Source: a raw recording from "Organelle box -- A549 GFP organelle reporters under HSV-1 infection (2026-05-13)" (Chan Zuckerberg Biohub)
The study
Live A549 human lung adenocarcinoma cells, each well carrying one GFP-tagged organelle marker, are left uninfected or infected with mCherry-tagged herpes simplex virus 1 (HSV-1) at MOI 3 and imaged by spinning-disk confocal.

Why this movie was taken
It is one recording of a collection that films several organelle markers with and without infection; nobody chose it for what it shows. This is an infected well with GFP-GOLGA2. Four panels of the same field: top left, GFP-GOLGA2 (Golgi apparatus marker), a maximum projection that may not span the cells' whole depth; top right, label-free phase reconstructed from brightfield, one plane; bottom left, the virus's mCherry, which fills infected cells, one plane; bottom right, Hoechst (DNA), one plane. Eight frames, at 0, 3, 6, 9, 12, 15, 18 and 21 h after virus was added; 0.352 µm per pixel. Fluorescence is shown with gamma 0.7 and fixed contrast; the brightest parts can saturate. Bleaching, drift and focus are not corrected, and cells can move, divide or detach unseen between frames. Uninfected fields (well A2) with the same marker and layout serve as the comparison. Fields of one well may overlap and are not independent replicates.

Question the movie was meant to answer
Do the Golgi marker, cell shape, nuclei and viral mCherry signal change over 21 h after virus is added, and if so when and in which cells?

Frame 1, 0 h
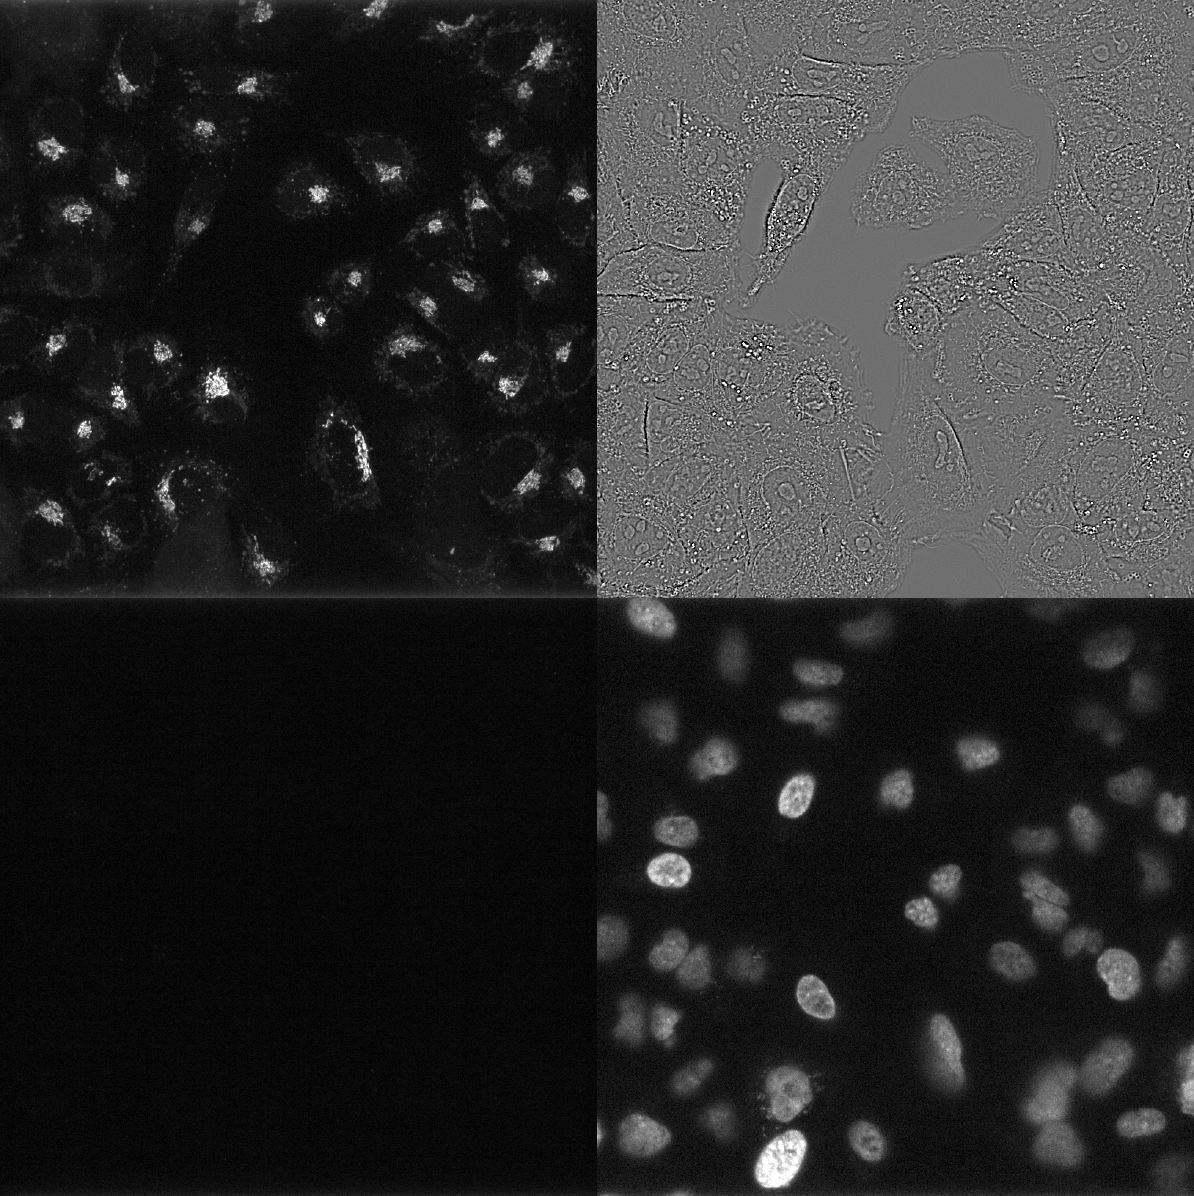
The A549 cells, a lung adenocarcinoma epithelial line, form a nearly confluent sheet around a cell-free gap, and at 0 h they show no sign of viral gene expression. GOLGA2 (GM130) is a matrix protein of the cis-Golgi that helps tether incoming vesicles and link stacks into a ribbon, which microtubules and dynein normally hold near the centrosome. Most cells here fit that arrangement, with one compact GFP-GOLGA2 cluster beside the nucleus; a few carry a ribbon stretched along the nuclear edge, and some have scattered puncta, so Golgi shape already varies before infection could explain it.

The cells are flat and spread, their nucleoli show in phase, and Hoechst marks mostly smooth oval nuclei, whose differing brightness may partly reflect depth in a single plane. Two small neighbouring nuclei with small Golgi clusters are possibly recent daughters.

The virus's mCherry is at background everywhere, as expected before the genome reaches the nucleus and is transcribed, so infected cells cannot yet be identified. At a nominal MOI of 3, most should receive virus. In other cells, HSV-1 sends its glycoproteins through the Golgi, acquires its final envelope from trans-Golgi or endosomal membranes, and disperses the Golgi late. The movie tests whether and when that happens here.

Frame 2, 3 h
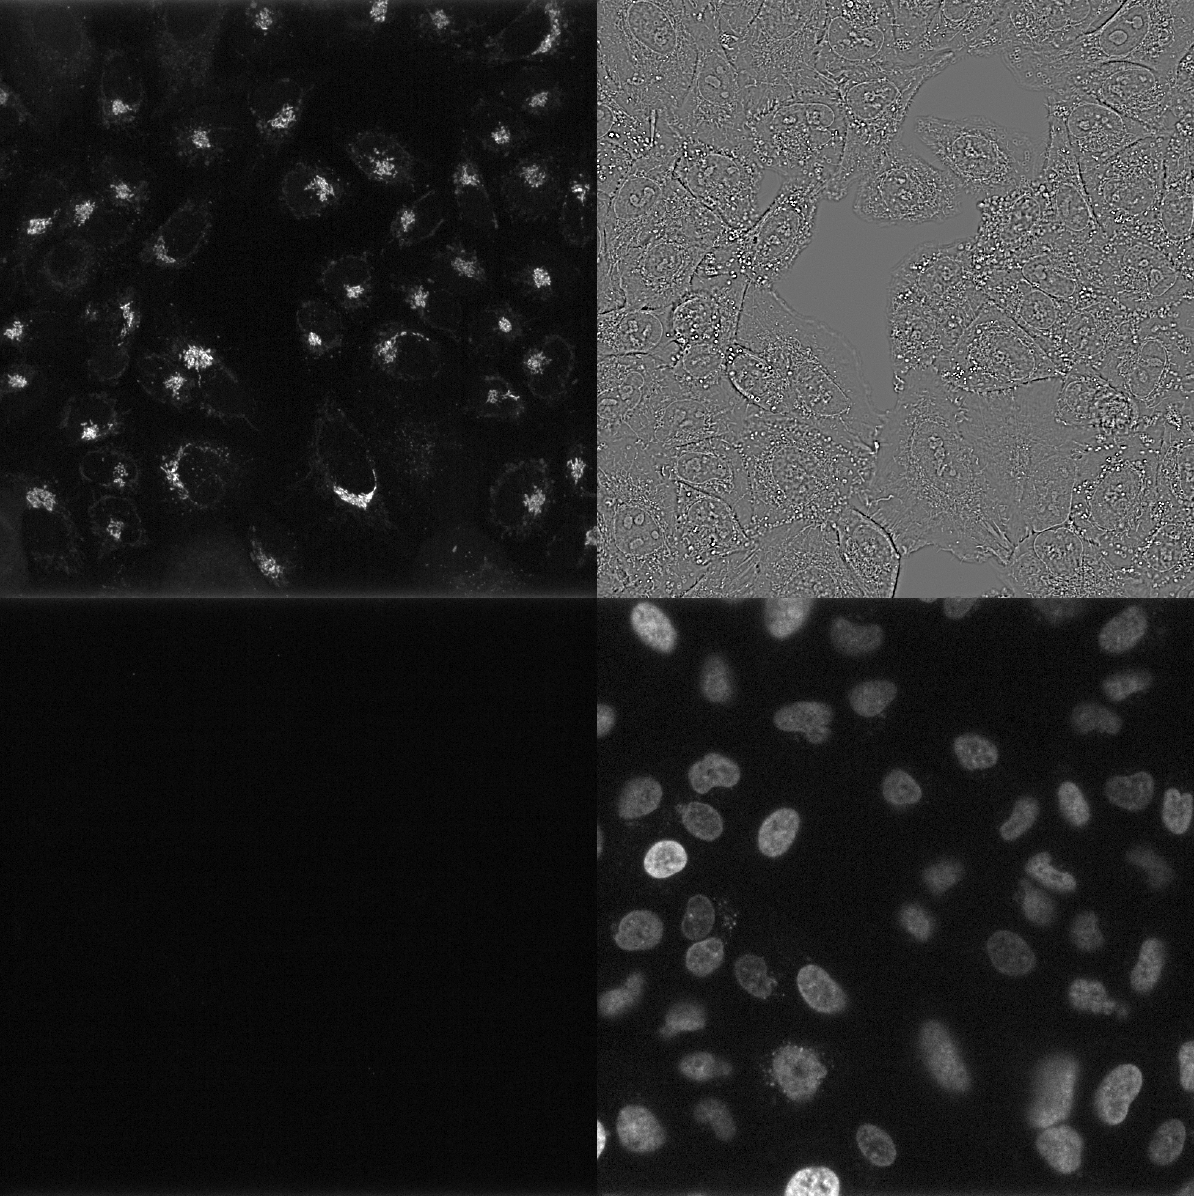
The cells are still behaving like a healthy, motile epithelial sheet at 3 h, with no detectable sign of infection. Viral mCherry remains at background. In other cells HSV-1 immediate-early transcription is often under way by now, but the reporter must also be translated, mature and accumulate, so silence here does not mean the cells are uninfected.

GFP-GOLGA2 remains in compact juxtanuclear clusters in most cells, so the Golgi has not dispersed. In the large cell below the gap, the ribbon has moved from along one side of the nucleus to one end, probably as the centrosome and nucleus shifted relative to each other.

Cells bordering the gap have crept inward, one spreading a broad, thin lamella. The two small neighbouring cells, one rounded at 0 h, now lie flatter, which supports recent division. Their nuclei have also dimmed by about half, but Hoechst falls across this field, and nearly as much in uninfected fields, so the dimming says little about division. Hoechst-positive specks beside a few nuclei were partly present at 0 h, so they are not evidence of viral DNA; dye in lysosomes or mitochondrial DNA are possible sources.

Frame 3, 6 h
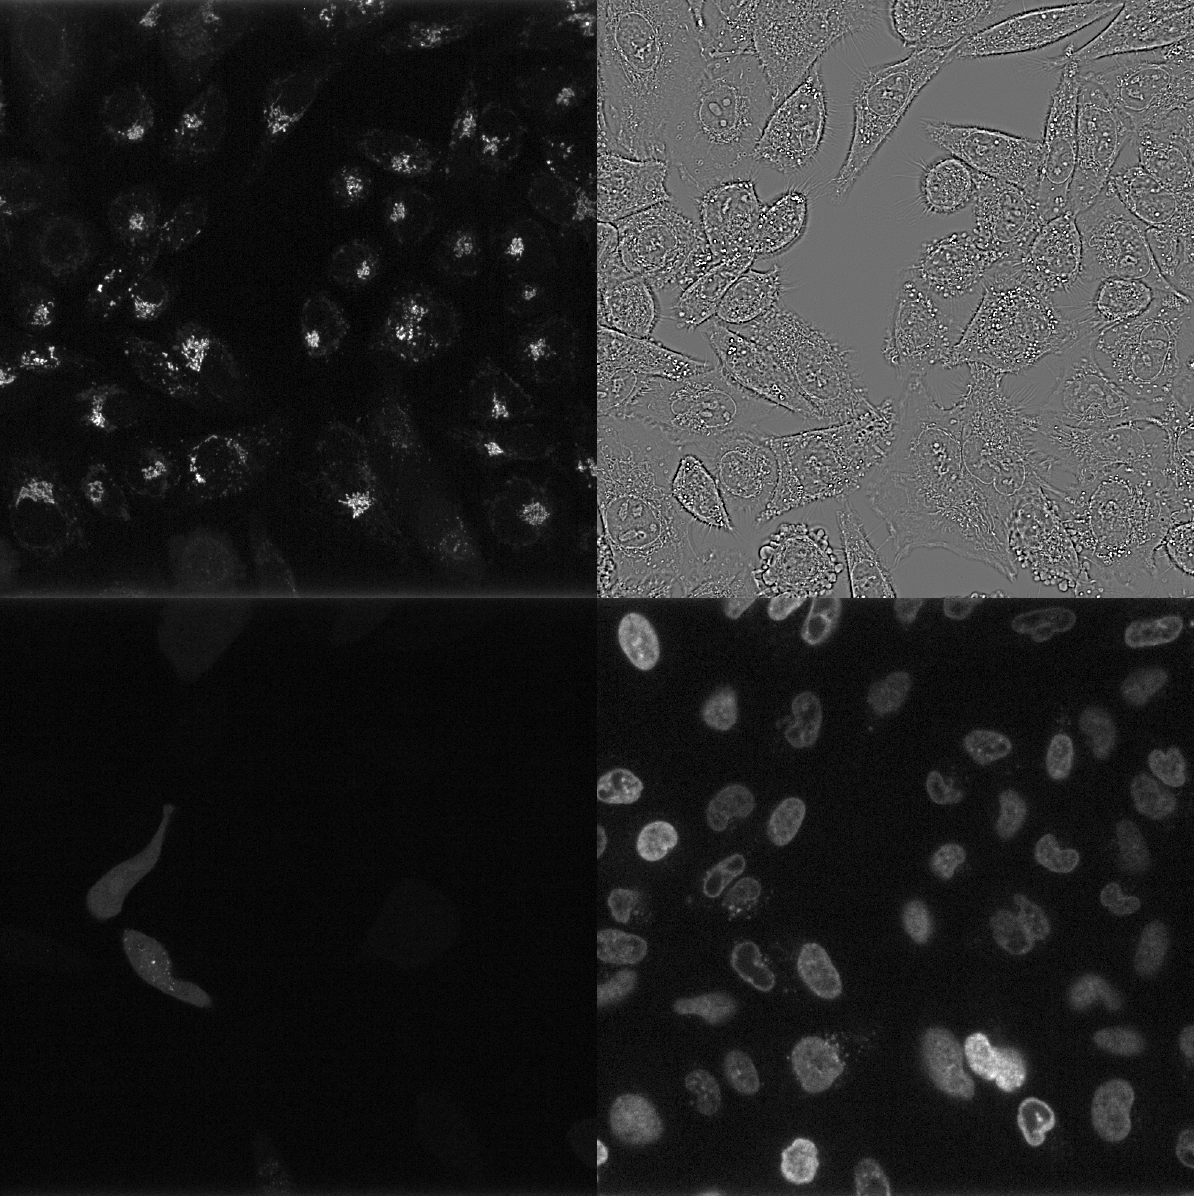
Infection has become visible between 3 and 6 h, starting at different times in different cells. Two neighbouring elongated cells on the left now contain clear viral mCherry, and a few others are only faintly positive. In the two brightest, Hoechst-stained chromatin forms a thin rim around a dark interior. HSV-1 replication compartments are known to enlarge and push host chromatin outward, so that is the likely cause, though viral DNA is not labelled. A nucleus in a barely positive lower cell is rimmed just as strongly, so nuclear remodelling can precede strong reporter signal.

In the two bright cells GFP-GOLGA2 lies in scattered fragments, consistent with early Golgi dispersal, though the cells have shifted too much for their earlier clusters to be traced securely. Most other cells keep compact clusters.

The sheet has loosened: many cells have narrowed, leaving fine retraction fibres and wider gaps, and one is blebbing without detectable mCherry. Uninfected fields keep spreading over the same hours, so the retraction probably reflects infection still below reporter detection rather than imaging stress. Weakened adhesion and cytoskeletal remodelling probably underlie it.

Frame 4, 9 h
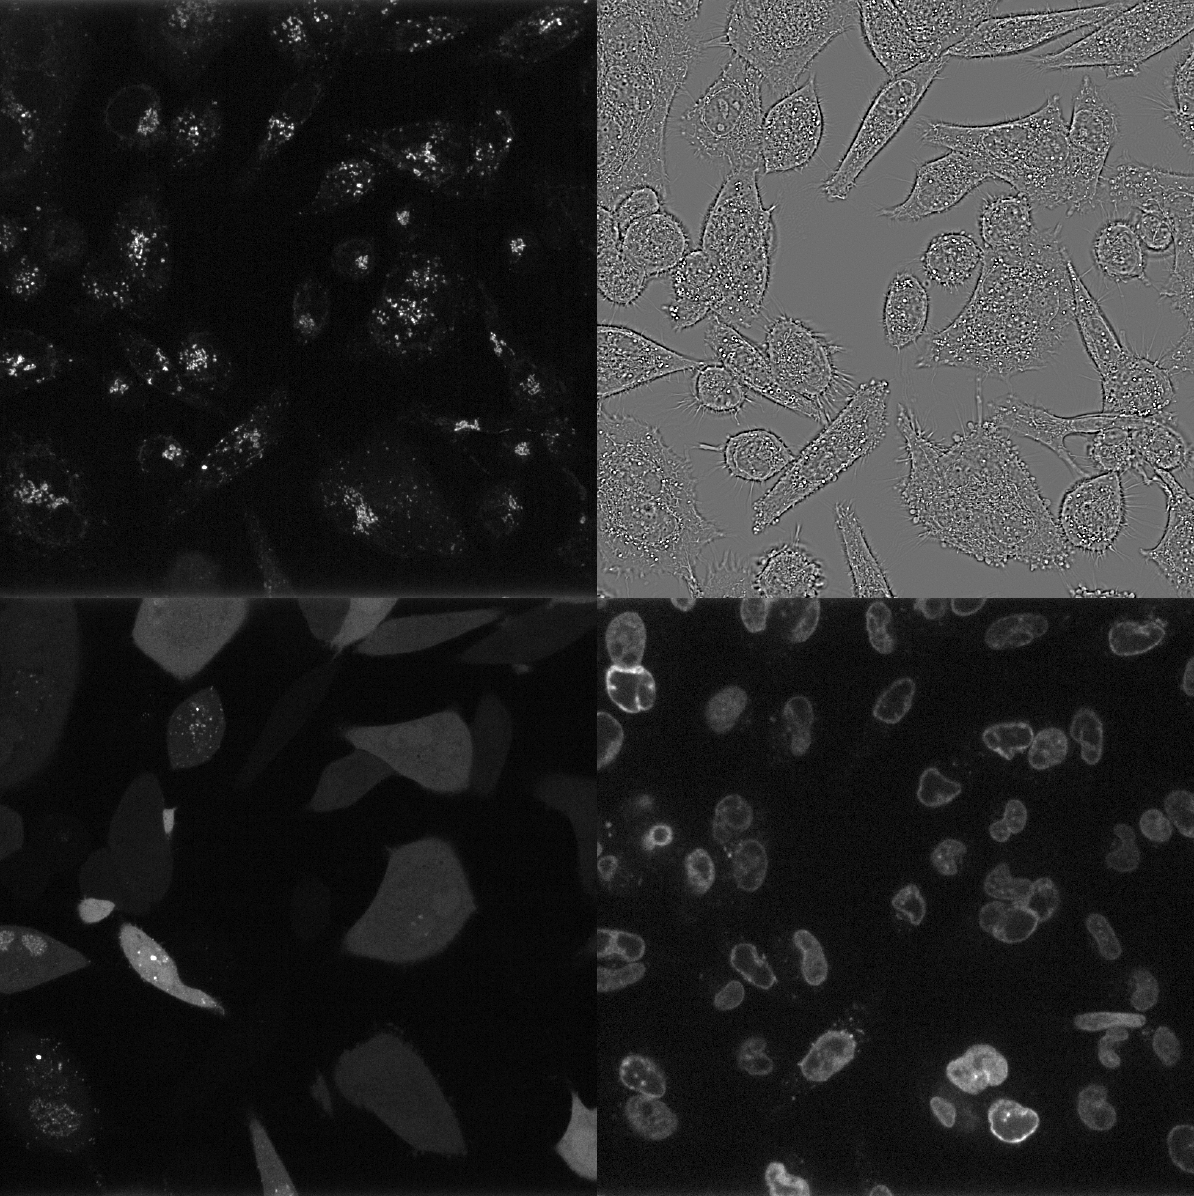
Viral expression has spread from two clearly positive cells to more than a quarter of the field, though brightness varies widely, as expected if infections started or progressed at different times. In a spindle cell at the left edge, mCherry forms two granular patches matching chromatin-poor areas of the nucleus; viral replication or assembly sites are likely, but unproven. Chromatin-rimmed nuclei are now common, extending the replication-compartment pattern.

GFP-GOLGA2 has broken from compact clusters into dispersed puncta in several mCherry-positive cells, most clearly the large central one, while some dim or negative rounded cells keep a tight cluster. Dispersal therefore broadly accompanies reporter expression, but not strictly: the weakly positive lower-left cell and the left-edge spindle cell keep clusters. The cluster beside the large lower positive cell lies in its barely positive neighbour.

Some cells have probably fused. The central cell, with two or three nuclei at 6 h, now holds four under continuous mCherry. The lower-left cell now has two nuclei and an elongated Golgi cluster where a separate dart-shaped neighbour stood before, although overlap could look alike.

The sheet has separated further, with cells rounding onto retraction fibres or becoming angular. Rounding does not track mCherry, but uninfected fields keep spreading, so infection below detection is the likelier explanation.

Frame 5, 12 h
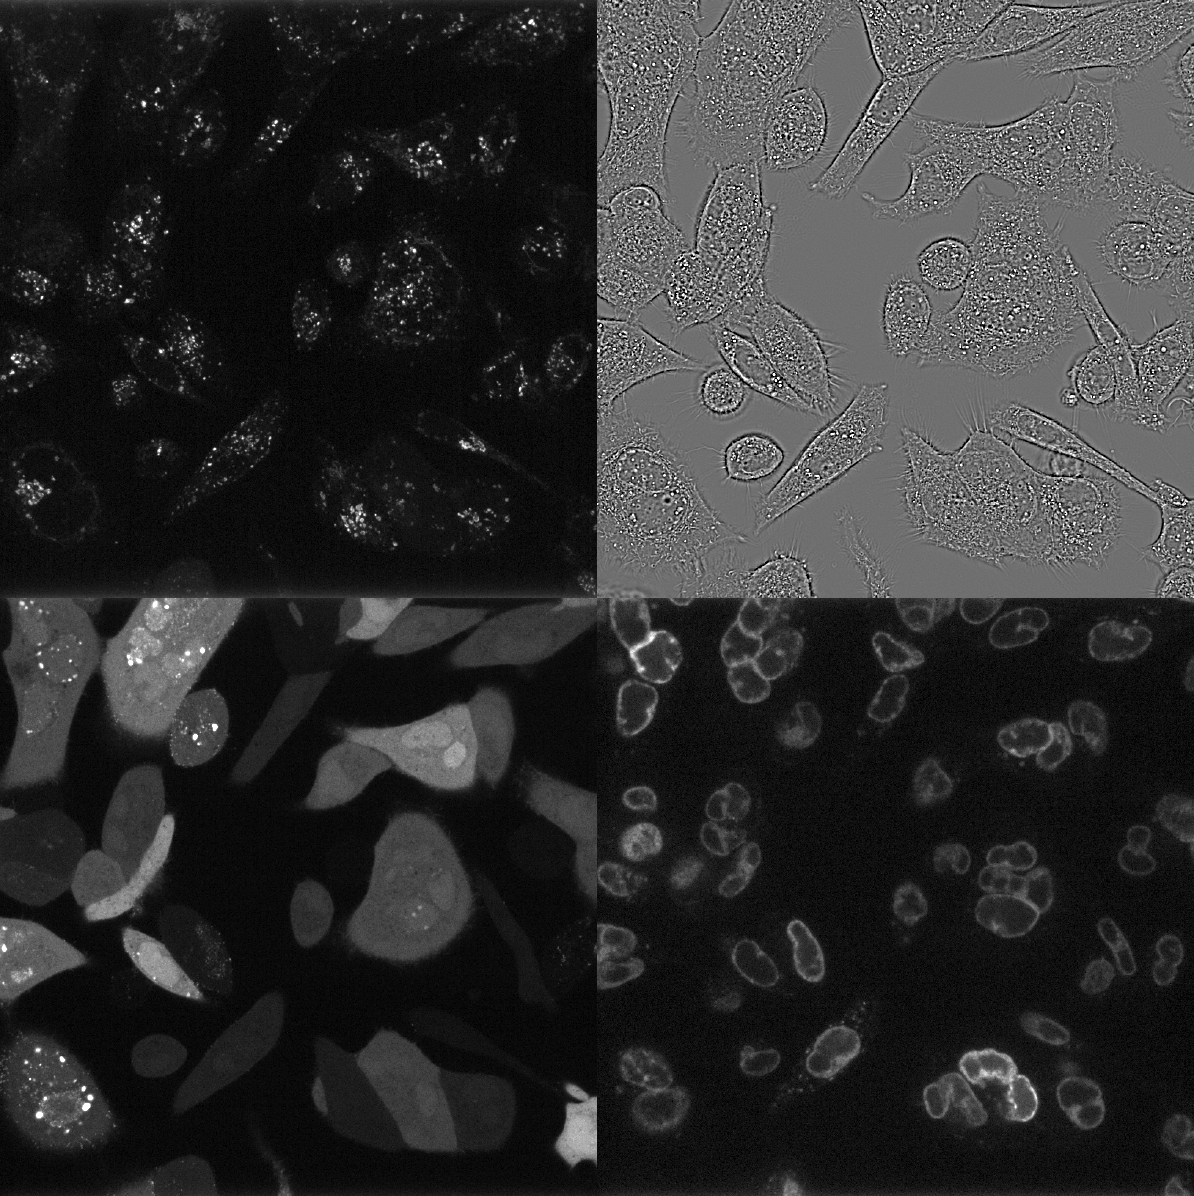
Viral gene expression has intensified between 9 and 12 h, and most cells now contain at least some mCherry, although levels still differ several-fold. Some cells are filled diffusely, with extra signal in the nucleus, as in the triangular upper cell. Others, including the large lower-left cell, contain larger, brighter foci than at 9 h; reporter aggregates or virus-associated structures are possible.

Chromatin-rimmed nuclei are now widespread, consistent with expanding replication compartments. GFP-GOLGA2 has loosened into scattered puncta in more cells, including several with tight clusters at 9 h, so Golgi dispersal is progressing. The lower-left cell still retains a cluster despite its bright foci.

Several rounded cells have flattened again, so rounding was partly reversible rather than terminal. In the large lower group, mCherry steps sharply between neighbours, showing largely separate cytoplasms and arguing against fusion among them. Clustered nuclei under continuous mCherry in the upper-left and central cells keep fusion plausible there.

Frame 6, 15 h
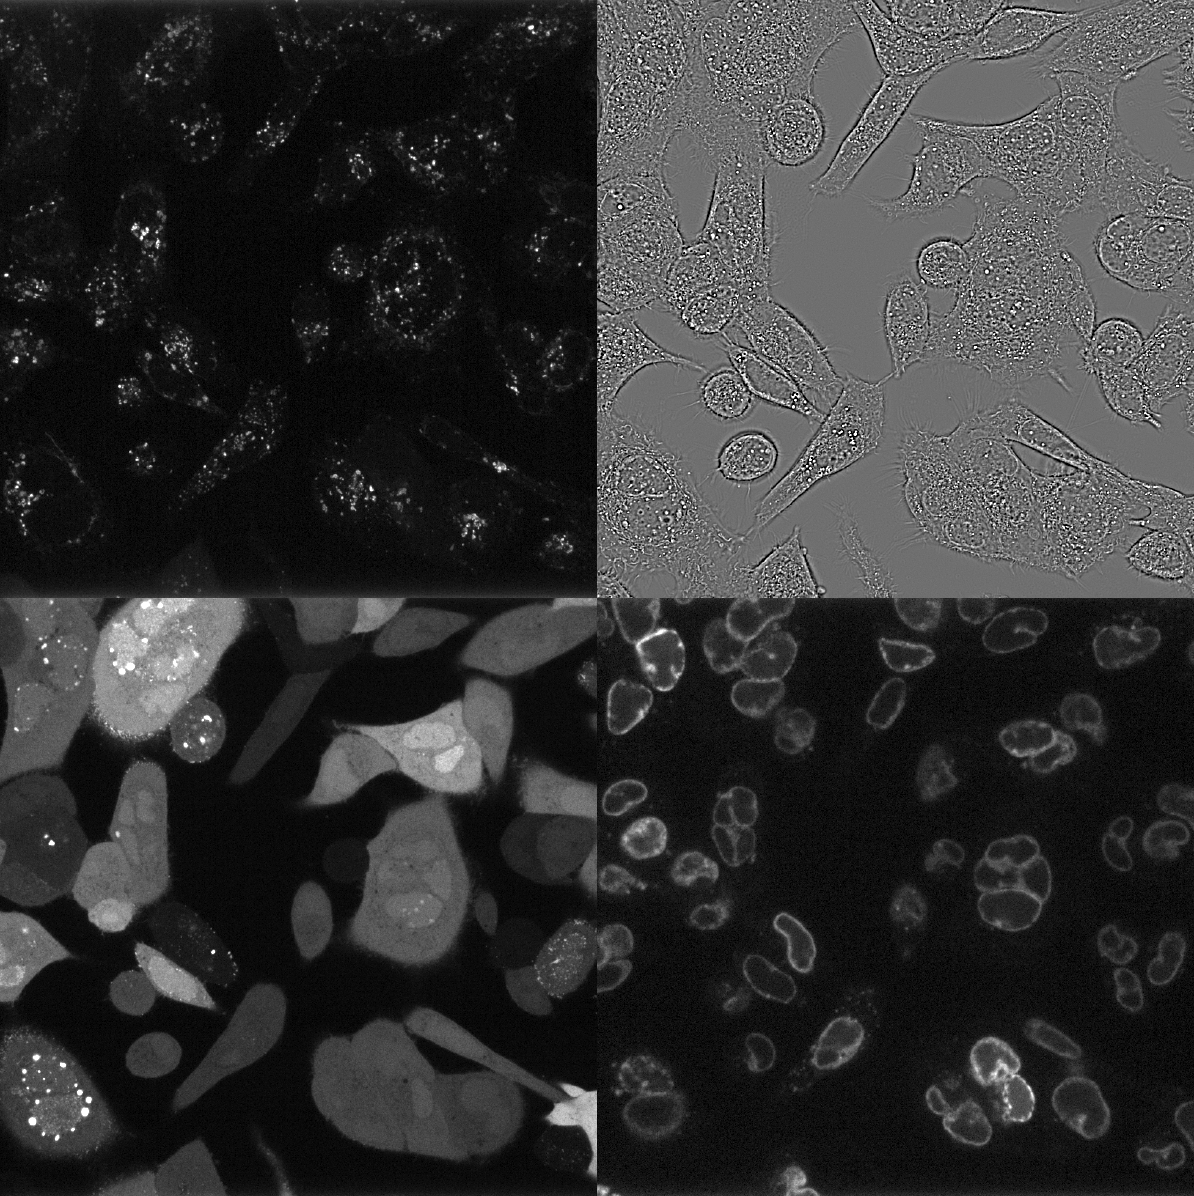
Fusion now looks likely in the large lower group, between 12 and 15 h. The sharp mCherry step between its left and middle cells has gone: the dim left cell rose more than threefold while its brighter neighbour rose only slightly, bringing both to nearly a common level, as expected if their cytoplasms mixed. Rapid expression in the left cell alone would be less likely to erase the border so completely. The right-hand cell also brightened but stays dimmer behind a visible step, so its mixing is uncertain. HSV-1 glycoproteins can drive such fusion, though neither they nor membranes are labelled.

Elsewhere expression is still rising. The spindle cell beside this group has gone from barely positive to clearly bright, and some rounded cells that were nearly dark at 12 h, including one touching the central cell, are now faintly positive, which fits late or slow infection. The central cell's clustered nuclei have fuller, smoother chromatin rims, probably because replication compartments keep expanding.

The lower-left cell's Golgi cluster has loosened toward puncta as its mCherry foci, now ringing both nuclei, enlarged. Dispersal remains uneven: the lower group keeps clusters, and the elongated left-central cell's puncta have regrouped. A bright crescent-shaped cell beside it has probably rounded up, but most cells remain attached.

